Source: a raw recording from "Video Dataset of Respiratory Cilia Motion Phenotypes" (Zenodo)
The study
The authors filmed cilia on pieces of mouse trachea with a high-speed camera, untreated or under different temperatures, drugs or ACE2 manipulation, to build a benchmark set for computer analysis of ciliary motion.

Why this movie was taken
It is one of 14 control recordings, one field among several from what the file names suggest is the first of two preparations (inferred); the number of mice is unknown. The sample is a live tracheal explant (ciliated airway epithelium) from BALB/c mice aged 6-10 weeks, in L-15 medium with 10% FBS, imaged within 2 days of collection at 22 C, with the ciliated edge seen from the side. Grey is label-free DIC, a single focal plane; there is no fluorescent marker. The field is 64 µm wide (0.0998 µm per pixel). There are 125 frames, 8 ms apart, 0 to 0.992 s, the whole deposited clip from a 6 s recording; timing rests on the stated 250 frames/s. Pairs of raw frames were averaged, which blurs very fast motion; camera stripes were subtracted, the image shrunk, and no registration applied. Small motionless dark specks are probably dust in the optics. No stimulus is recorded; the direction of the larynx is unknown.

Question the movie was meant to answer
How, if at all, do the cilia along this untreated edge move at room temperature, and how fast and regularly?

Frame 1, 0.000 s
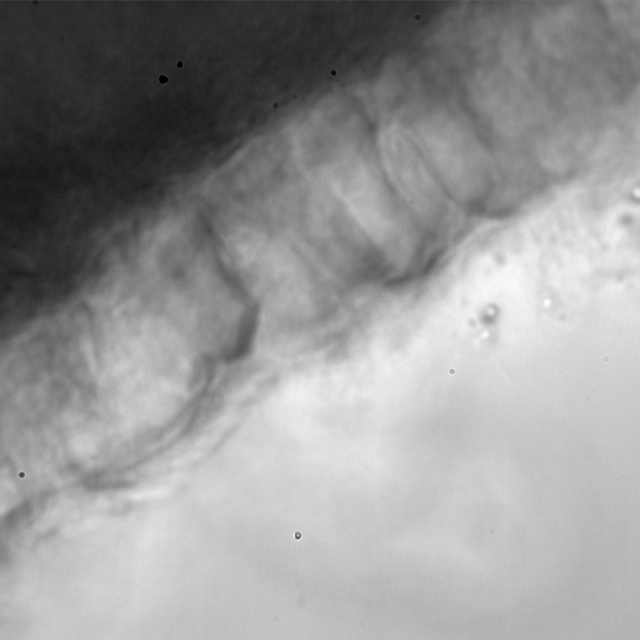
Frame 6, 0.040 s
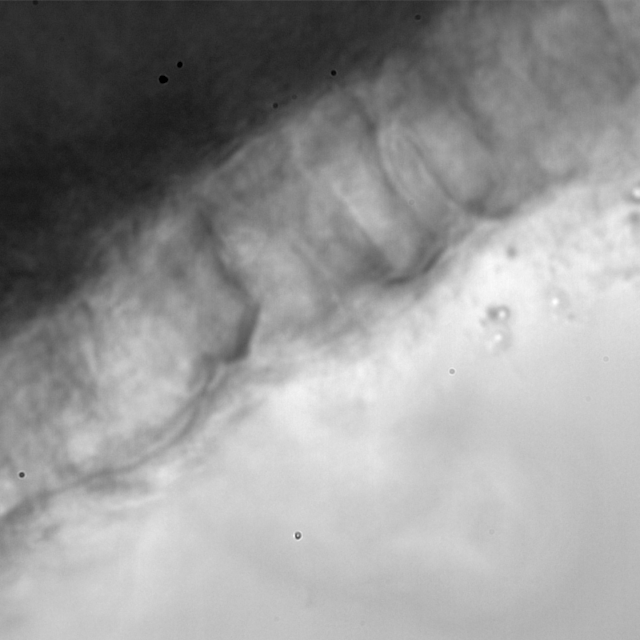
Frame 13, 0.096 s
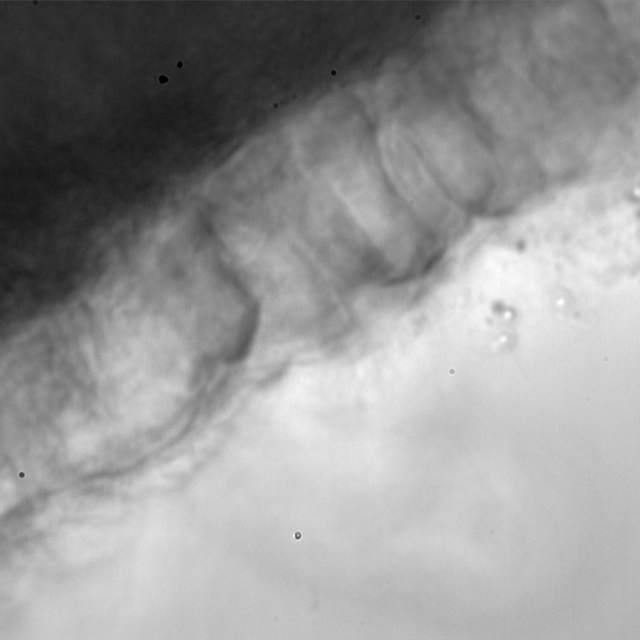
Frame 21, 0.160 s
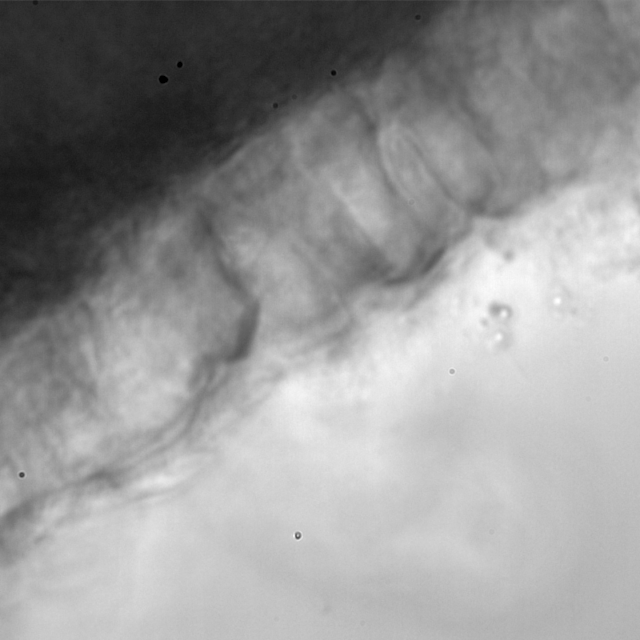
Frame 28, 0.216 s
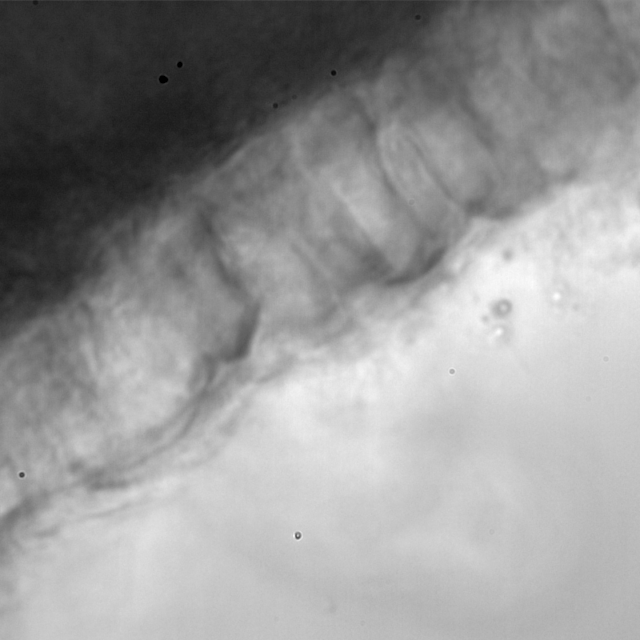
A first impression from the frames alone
The dome's slow beat may be locked 1:2 to the 6 Hz beat beside it. The notes treat the dome (about 3 Hz) and the neighbouring cell with its flow (about 6 Hz) as independent clocks. In the frames, the dome's far-side strand is gathered near 0.10-0.14, 0.39-0.45 and 0.70-0.82 s. The step between the neighbouring cell and the dome is exposed near 0.11-0.14, 0.45 and 0.76-0.82 s, and is not clear at the pushes in between (about 0.28 and 0.61 s). These events fall at pushes 1, 3 and 5, about 0.33 s apart, which is twice the 0.17 s flow period. Inference: the two arrays could be subharmonically locked through the fluid, or one array could alternate stroke shape on successive beats. Against this, the notes report the dome's strands sharpening again by 0.952 s, at push 6 and earlier than a strict 1:2 rhythm predicts. Three slow cycles cannot separate locking from chance.

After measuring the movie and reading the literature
Slow dome cilia are not locked to neighbour
In a one-second film of mouse windpipe, cilia on one bulging cell beat a little over three times a second beside cilia beating about six times a second, and in all five beat-to-beat intervals measured the slow beat came too early to be taking exactly two fast beats each time.

First, what could not be tested: the proposed checks were tens of cycles and stopping one cell. This clip holds one dome, one neighbour and about three slow cycles. The cause of the slow beat is untested, and the result applies to this pair and this second only.

The film shows a live mouse tracheal edge in profile. Beside a bulging cell, the dome, a neighbour's cilia beat quickly while a strand on the dome's far side swings slowly. The first reader proposed that the slow beat takes exactly two fast beats.

The two rhythms are real: 3.17-3.25 Hz on the dome, 5.89-5.99 Hz on the neighbour, step and near-surface particle. The reader's three event times are also right.

The ratio is not 2. The strand crosses a fixed height every 0.304 s on average, where 1:2 needs 0.338 s. All 5 of 5 intervals, from three swings, take fewer than two fast beats on each of three fast clocks: 1.73-1.89. The dome gains about half a fast beat over three cycles, which also explains the early return at 0.952 s. As a positive control, the same dome pixels re-timed to exactly half rate are recovered at 1.98-2.00.

Against this reading: with a generous jitter of 0.2 fast beats, locked runs match the outward shortfall in 1.3-4.4% and the inward one in 5-11%. Step and particle, meant as a same-rate control, themselves drift by 0.03 cycle per beat, about a third of the 1:2 drift. Some outward crossings required extrapolating the fast clock.

Alternating strokes are not supported: the neighbour and particle show no half-rate peak. The step patch does show a slow component, at the dome's rate and next to the dome.

Processing: projection of several layers can mix two rhythms in one patch, as at the step, but cannot shift a rate. Pair-averaging gives 125 frames/s, far above these rates, and a timing error would not change a ratio. The 1 s excerpt is the real weakness: it let a ratio near 1.8 look like 2, and hides any later locking.

The ordinary explanation is a mosaic of beat rates. Adjacent plateaus of different rate occur in all 3 other movies opened; 0 of 19 borders lie within 5% of 2, though one excluded single-block pair is near 2. The nearest paper opened, PMC9940908, reports such patches limiting synchrony in zebrafish. What remains is one measured mouse pair: ordinary. The record does not discuss it; its dissertation was unavailable.

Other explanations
1) Sustained 1:2 locking through the fluid. For: three events fall near pushes 1, 3, 5, and the ratio is within 10% of 2. Against: 5 of 5 intervals short; ratio 1.8-1.9; strict fit worse; positive control recovers 2. About 0.02 for this clip.

2) Intermittent 1:2 locking with slips. For: noisy oscillators can slip. Against: the shortfall is spread over all intervals rather than one jump. Cannot be excluded outside the clip. About 0.04.

3) One array alternating stroke shape. For: the step patch has a 3.25 Hz component of 0.44 of its fast amplitude, and 0.36 at 2.95 Hz. Against: that patch borders the dome and the peak is at the dome's rate. In the neighbour patch the amplitude ratio is 0.12 at 2.95 Hz and 0.11-0.14 at most other test rates (0.06 at 2.2), so there is no peak there; in the particle it is 0.06, against 0.03-0.13 elsewhere. About 0.03.

4) Weak interaction without locking, or another ratio such as 5:9: untested, too few cycles. A particle cluster farther out carries both rhythms (0.47 µm at 3.35 Hz, 0.33 µm at 5.7 Hz in x), which shows shared fluid, not locking. A 5.7 Hz patch also lies beyond the dome, so the source of the particle's 5.9 Hz motion is not settled.

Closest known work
NEAREST: PMC9940908 (opened, a check, passages): in zebrafish nose and adult brain, beat frequency is heterogeneous in stable patches, which limits synchrony to local domains. Same kind of mosaic; differs in animal and tissue, and the passages give no frequency ratio between neighbours. Left as new here: only one measured mouse trachea pair that is near, but not at, 2.

PMC4113993 (opened, a check, passages): paired Volvox cells; close pairs lock despite up to 10% intrinsic difference, distant pairs drift about linearly. Same relative-phase test; differs in being 1:1 in isolated algae.

PMC3973360 (opened, a check, passages): defines n:m locking as a bounded phase difference and describes slips in Chlamydomonas. Same criterion, other organism.

PMC8008965 (opened, a check, passages): in wild-type mouse trachea most cilia beat in unison at 9.8 Hz; nNOS knockouts are slower and uncoordinated. Same tissue; the slow, mixed rates here differ from its wild type.

PMC9178357 (opened, a check, passages): mouse airway at room temperature, about 14 Hz in L-15 medium with 10% FBS. Same preparation type; faster.

PMC13672628 (opened, a check, passages): measures a frequency correlation length; no pair locking in the passages read.

No paper on 1:2 locking between ciliated cells appeared in checks or 23 (title and abstract searches only).

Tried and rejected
Strict half-rate fits: worse than the free ratio. A phase curve from two principal components rises overall by about 0.7 fast cycle but is noisy within a beat, so crossing times were used. A tracker script failed on a library argument. The outer particle cluster changes focus early and was not used as a clock. An earlier locked simulation used only the particle clock's cut-off, and its all-interval cut-off of 1.85 is exceeded by some measured intervals; it is replaced by a check, which uses each clock's own values. The 3.75/7.55 Hz pair was tested as a true 1:2 case and is indistinguishable from a harmonic. Outward crossings at 0.040 s (all clocks), and the last ones on some clocks, lie outside the fast events and needed extrapolation; the inward crossings on the falling-particle clock need none and give 1.78 and 1.76.

